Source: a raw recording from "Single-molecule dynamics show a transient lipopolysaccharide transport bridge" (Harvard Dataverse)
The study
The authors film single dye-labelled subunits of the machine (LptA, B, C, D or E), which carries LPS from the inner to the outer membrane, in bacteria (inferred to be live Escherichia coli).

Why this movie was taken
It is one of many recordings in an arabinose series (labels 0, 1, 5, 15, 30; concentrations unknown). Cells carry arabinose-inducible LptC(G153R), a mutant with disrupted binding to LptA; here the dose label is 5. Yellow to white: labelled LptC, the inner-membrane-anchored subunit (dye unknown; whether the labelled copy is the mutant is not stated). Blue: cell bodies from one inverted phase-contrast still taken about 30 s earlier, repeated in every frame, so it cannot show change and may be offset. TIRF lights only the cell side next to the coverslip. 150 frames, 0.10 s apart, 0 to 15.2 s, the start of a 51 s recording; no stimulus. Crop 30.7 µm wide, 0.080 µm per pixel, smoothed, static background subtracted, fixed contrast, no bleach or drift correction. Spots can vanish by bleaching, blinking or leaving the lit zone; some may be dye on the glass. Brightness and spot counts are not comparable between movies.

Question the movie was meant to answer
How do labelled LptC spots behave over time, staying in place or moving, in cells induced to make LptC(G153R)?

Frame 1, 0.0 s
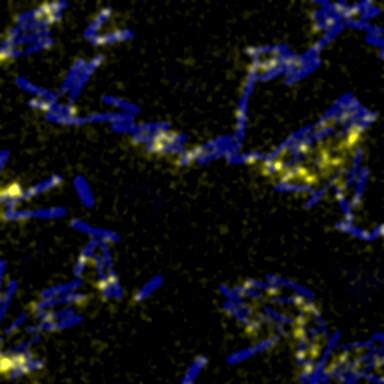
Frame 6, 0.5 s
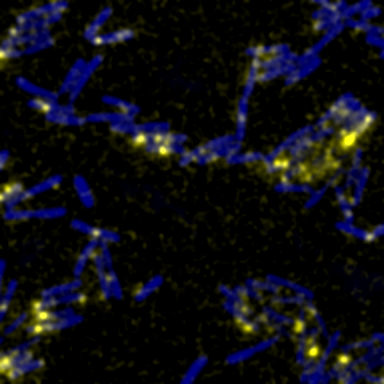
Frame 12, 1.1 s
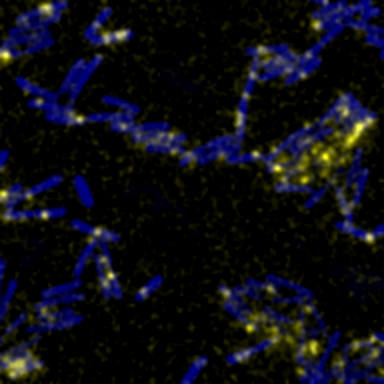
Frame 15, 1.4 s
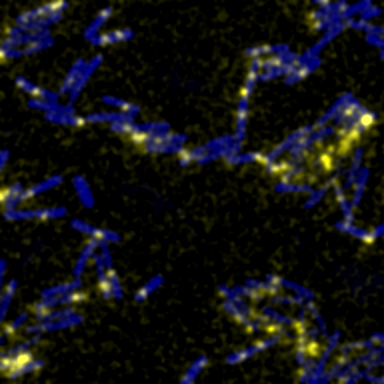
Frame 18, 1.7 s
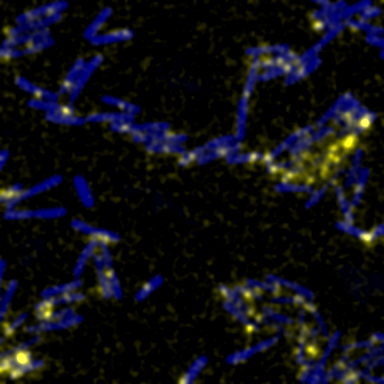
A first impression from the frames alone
The densest labelled LptC lies where the phase still shows little or no cell body. In the clump close-ups the strongest, constantly reshuffling LptC signal fills a zone with almost no phase-derived body signal. The well-outlined rods along the clump's upper edge carry fewer, discrete spots. The looping group shows the same on its inner flank. The boundary is stable for 15 s, so it is not a passing fluctuation. Possible causes: low-contrast ghost or plasmolysed cells that keep a fluid, dye-accessible membrane; stacked cells whose phase contrast fails; or cells that moved after the still. If it is ghosts, much of the mobile pool would come from unhealthy cells and would bias any estimate of the bridged fraction.

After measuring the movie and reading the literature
Faint clump centres are a phase-contrast artefact
In one large bacterial clump the rods that look faint in the phase image do carry more labelled LptC than their neighbours, but their faintness is what crowding alone predicts from five other movies, so it gives no sign of ghost cells; why they are brighter in LptC is untested.

What could not be tested comes first. Ghost cells need raw phase, a membrane dye and a viability dye; none is available. The fluctuation test for mobility lacks a clean control: off-cell spots were slower than cells in only 3 of 5 movies. The source paper could not be read.

LptC is an inner-membrane protein, so its signal should mark every labelled cell touching the coverslip. The first reader saw the strongest signal where the phase shows little cell body. That holds in part in 1 of 3 named places. In the large clump, rods in the faint zone carry 81 units against 50 for the other rods. But the brightest object is a rod outlined clearly in a check, and over all pixels phase and LptC are unrelated (r = 0.03). In the loop and the corner, whole pixels go the opposite way (r = 0.27 and 0.60), while rod axes of the larger clumps there give a weak link in the reader's direction (-0.17 and -0.39).

The faint zone contains cells: rods appear on a square-root display, and LptC fluctuations follow them better than 98% of shifted comparisons.

Why are they faint? In 16 of 16 clumps from 6 movies, rods grow fainter as crowding rises, in uninduced cells too. A fit to the five other movies predicts phase 35 for the main faint zone; it is 31. So crowding alone accounts for it. SyMBac, which I opened, describes this shade-off in colony centres. That it is shade-off here rather than real loss of cytoplasm is inferred.

Why are they brighter in LptC? Untested. LptC rises with crowding in 6 of 6 fields, and weaker fluctuations per unit brightness fit blur from neighbours. Yet a residual link remains in the large clump (-0.28), while fainter rods are brighter in 11 of 16 clumps and not in 5.

Processing matters: the phase is one still with a clipped floor, so weak rods become black; averaging 150 LptC frames blurs neighbours together; crops were chosen as spot-rich; and offsets of up to 4 px locally, 6 in one movie, are present. These could produce the emptiness and some of the excess, but not the matched ridges.

Shade-off for the faintness: about 88%. Ghost cells: about 5%. Within these 16 clumps the overlay should not be read as cell health or used as a mask.

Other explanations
(1) Registration or cell movement since the still, about 7% as main cause. For: offsets are 1-2 px in five movies, (-6,-4) in other4; local best offset is 4 px down for clump and loop. Against: at the clump it lifts r only from 0.49 to 0.51. (2) Ghost, plasmolysed or dead cells, about 5%. For: 1.6x LptC on faint rods of the large clump and partial r -0.28 fit dye-accessible cells. Against: faintness matches the crowding prediction (31 vs 35), occurs in uninduced movies and goes with positive LptC-phase rho in 5 of 16 clumps. The decay test does not discriminate well: off-cell spots decay more slowly than cells in 3 of 5 movies (0.69-0.82) but faster in 2 (0.42, 0.49). (3) Haze, stacked cells or summed blur: possible contributor to the LptC excess; covariance per mean is lower over faint phase (7.2 vs 11.0 clump, 7.4 vs 17.8 loop). (4) Chance variation in labelling between cells: possible contributor, not tested.

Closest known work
Nearest: PMC9710168 (SyMBac; passages opened). Same: shade-off near the centre of a monolayer colony and darker edge cells, in phase images of bacteria. Differs: no Lpt, TIRF or single molecules. What is left as new: nothing about biology; only that this dataset's overlay shows the known effect. PMC6988830 (passages opened): defines shade-off as interior intensity like the background; amoebae. PMC6372142 (passages opened): dye tracking in live bacteria, background dye on coverslip and in pad; no phase link. PMC10865782 (not opened, abstract): phage-lysed ghosts are less refractile rods; different cause of lysis. PMC10842706: source, not readable.

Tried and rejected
First-draft depth test (phase deep/outer 0.24-0.81 in 15 of 15 clumps) mixed rods with gaps and fused the large clump with the chain; replaced by rod-axis tests, which also showed that my first statement that phase hardly predicts LptC was too strong. Offset to place all signal on outlined rods: small gain. Faster bleaching in the faint zone: 0.77 vs 0.74 left. Bright spots at (284,178) and (249,328) are at phase 73 and 55, not empty. No molecule tracking: spots overlap. Not possible: raw phase, membrane dye, viability dye.

